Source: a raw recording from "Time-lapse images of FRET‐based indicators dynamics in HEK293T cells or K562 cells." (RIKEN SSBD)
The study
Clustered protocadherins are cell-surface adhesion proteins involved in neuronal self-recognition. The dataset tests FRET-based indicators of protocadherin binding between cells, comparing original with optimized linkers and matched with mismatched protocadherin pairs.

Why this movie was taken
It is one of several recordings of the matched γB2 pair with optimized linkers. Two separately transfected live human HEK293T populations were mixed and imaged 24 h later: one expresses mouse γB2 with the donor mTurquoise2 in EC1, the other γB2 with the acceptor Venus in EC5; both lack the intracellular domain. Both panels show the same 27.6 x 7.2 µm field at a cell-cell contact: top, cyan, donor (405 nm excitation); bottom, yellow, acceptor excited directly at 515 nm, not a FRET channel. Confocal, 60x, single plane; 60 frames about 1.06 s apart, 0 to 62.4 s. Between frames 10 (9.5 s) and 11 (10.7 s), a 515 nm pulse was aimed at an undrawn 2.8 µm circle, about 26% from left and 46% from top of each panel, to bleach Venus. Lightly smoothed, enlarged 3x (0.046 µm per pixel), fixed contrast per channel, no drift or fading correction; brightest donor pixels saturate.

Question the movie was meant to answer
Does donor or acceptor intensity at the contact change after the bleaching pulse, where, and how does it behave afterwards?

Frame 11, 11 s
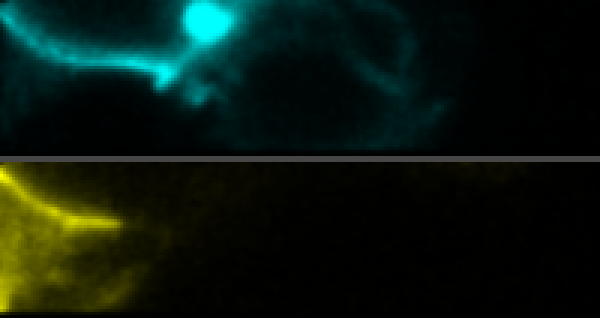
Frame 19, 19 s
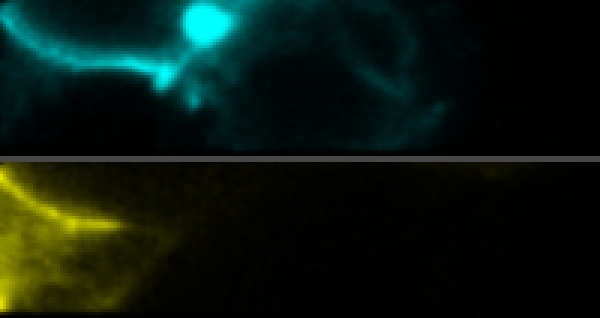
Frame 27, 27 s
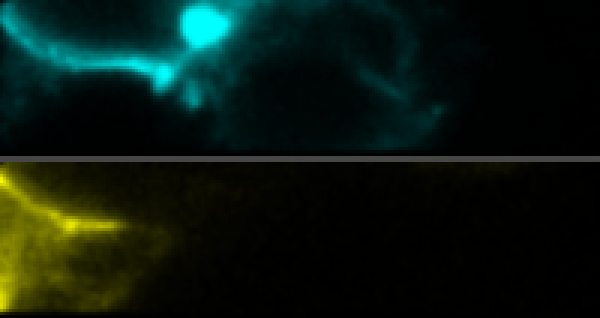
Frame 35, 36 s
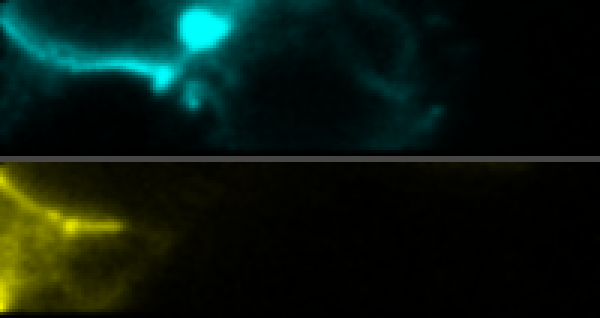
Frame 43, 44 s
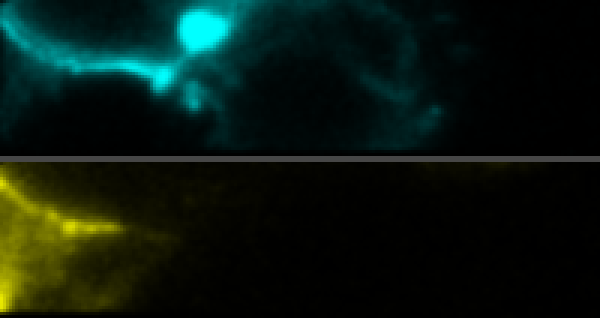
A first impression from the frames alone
ΓB2 without its intracellular domain keeps a sharp bleach edge for about 52 s while the whole adhesion moves. Seen: surviving Venus ends at the same place along the junction from 11 to 62 s, with no clear blurring, although the contact bows a few tenths of a micrometre into the Venus cell. Donor at the hook stays high. Known: an unbound membrane protein would usually blur such an edge within seconds, and clustered protocadherins can form trans/cis assemblies. Inference: the adhesion behaves like a nearly solid sheet that bends but does not mix, held by extracellular and membrane-spanning parts. A scarce supply of free γB2 would slow refilling but would not by itself keep the edge sharp.

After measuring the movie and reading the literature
Tailless protocadherin barely mixes along some cell contacts
In four of six recordings the border of a bleached patch of protocadherin lacking its intracellular part stayed nearly sharp for about 50 seconds along a cell-cell contact, while in one it clearly spread and in one it may have; what holds the molecules was not tested.

Tests that the interpretation needs and that are missing: a non-binding or cis-mutant protein, a mismatched pair, full-length gammaB2, bleaching of the donor, and a clean bleach on free membrane. None was among the movies that could be opened. The one non-contact border inside a bleach circle, the free edge of the Venus cell, also persisted in part but is too dim and mixed to decide. The cause is therefore untested.

What is seen is simpler. Protocadherin gammaB2 without its intracellular domain has lost its own cytoplasmic tail. Free in the membrane, it should blur a bleach border within seconds. In this movie the border keeps sigma 0.42-0.43 um and shifts by 0.01 um for about 50 s, while the contact moves 0.33 um. Artificial blurring shows that a diffusion coefficient of 0.003 um2/s or more would have been obvious. A wider fit did widen (0.54 to 0.82 um), through changes on the bright side rather than filling of the dark side.

Across the set, 6 of 6 movies fail to refill the bleached centre, but only 4 of 6 keep a nearly sharp border, at about 0.0012 um2/s or less (up to 0.0018 with the widest window). Some of these widen slightly. In 190214_09 the border clearly spreads (0.45 to 1.15 um), and in 190214_07 it spreads in two of three analysis windows. In both, the bright side loses more than the dark side gains, so slippage may contribute. Near-immobility is thus a property of some contacts, not shown for the construct in general.

Ectodomain binding is a reasonable cause: trans-FRET is present, bound LI-cadherin in HEK293 cells moves at 0.124 um2/s, and gammaB4 without its intracellular domain forms ordered arrays at HEK293 contacts. Crowding, trapping or slow exchange remain possible. 'Solid sheet' goes beyond the data, because stiffness was not measured. High donor signal shows lasting dequenching, not held donors.

The images are single planes without projection; light smoothing can blur but not sharpen a border. Movement below roughly 0.4 um or out of plane is hidden.

The source paper (PMC8593154) uses the bleach for FRET efficiency; by caption its Figure 2d plots Venus over time, but the parts read do not discuss mobility. The nearest known result is the gammaB4 array (PMC11830823). What remains new is live border persistence of a tailless protocadherin in 4 of 6 movies, in contrast to tailless E-cadherin: a modest new case of a known kind.

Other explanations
1. Non-specific trapping or crowding in the membrane or cleft (0.25 as main cause). For: the bleach border on the Venus cell's non-contact edge did not vanish (bleached point 0.22 -> 0.25, unbleached point 0.82 -> 0.56-0.60 of pre-bleach), and a non-binding E-cadherin mutant is itself 31% immobile. Against: that edge is dim, mixed with internal Venus, moving and fading; its fits are unstable (late sigma 0.8-1.55 um).
2. Slow diffusion with short-lived bonds (0.15). For: spreading in 190214_09 and perhaps 190214_07; slight significant widening at 190220_04 right and both Pre 190220_05 edges in some or all windows; the FRET ratio drops within a second of EGTA. Against: the main edge and 190220_04 left.
3. Scarce free gammaB2 (0.05). Explains poor refilling, not a sharp edge if molecules slide.
4. Artefact (0.05). Single confocal plane, no projection; smoothing is 0.11 um and can only blur; fits used single frames with 3-frame averaged tracking; 1 saturated Venus raw pixel before bleaching in the main movie. 190220_04 has 81 such pixels, so its ratios are less safe. Out-of-plane movement is unseen. Optical and bleach blur set a floor near 0.4 um.
5. Slippage, stretch or focus producing the spreading. Donor line width is unchanged after the pulse in both (0.55; 0.69 um), but donor peak in 190214_07 falls 169 -> 135. Loss on the bright side exceeds gain on the dark side in both (-0.184 vs 0.052; -0.138 vs 0.027), which simple mixing does not predict. Not resolved.

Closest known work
Nearest: PMC11830823 (opened by passages): gammaB4 without its intracellular domain forms an ordered zigzag at HEK293 contacts, full length does not. Same idea of tail-independent assembly; different isoform, electron microscopy, and no FRAP keyword hit. Left as new: live edge persistence of tailless gammaB2 at a contact, in 4 of 6 movies.
PMC3478510 (opened): LI-cadherin, without firm cytoplasmic binding, FRAP at HEK293 contacts; D 0.124 um2/s, full recovery in minutes. Same type of test, opposite result; cites E-cadherin up to 90% immobile or 0.0007 um2/s.
PMC4728362 (opened): tailless E-cadherin loses specific immobilisation. Same question, opposite result, other family and cells.
PMC8593154 (opened): source; FRET only.
PMC3847041 (opened): N-cadherin FRET with cis/trans mutants; no FRAP hit.
PMC4660814, PMC10544333 (opened by keyword): trafficking; no FRAP hit.
PMC5106212, PMC8901172 (abstracts only): Pcdh structures and chains.

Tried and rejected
Wide-window fit (main 0.54 -> 0.82 um) not taken as diffusion, for the reasons given; it remains a measurement against. Free edge as control: inconclusive. Donor profile as test of held donors: in the main movie donor outside the edge also rises (1.05 -> 1.12 at 1.2 um), and in 190214_09 the bleached-side donor falls 1.44 -> 1.27 while the flank rises 1.02 -> 1.14, consistent with mixing there; donor follows local acceptor, so it cannot show that donors are held. Edge position moved in other movies at the 1.4 um window: -0.24 (190214_09), +0.16 (Pre 190214_04), -0.10 and 0.00 (Pre 190220_05), -0.01 and +0.09 um (190220_04), +0.03 (190214_07). Pre 190214_04 shows fade-corrected change of -0.078 bright and +0.041 dark side, a weak sign of mixing. 190220_04 left has apparent negative D (-0.0007), which shows a systematic error of about 0.001 um2/s. Last literature search refused at the limit.

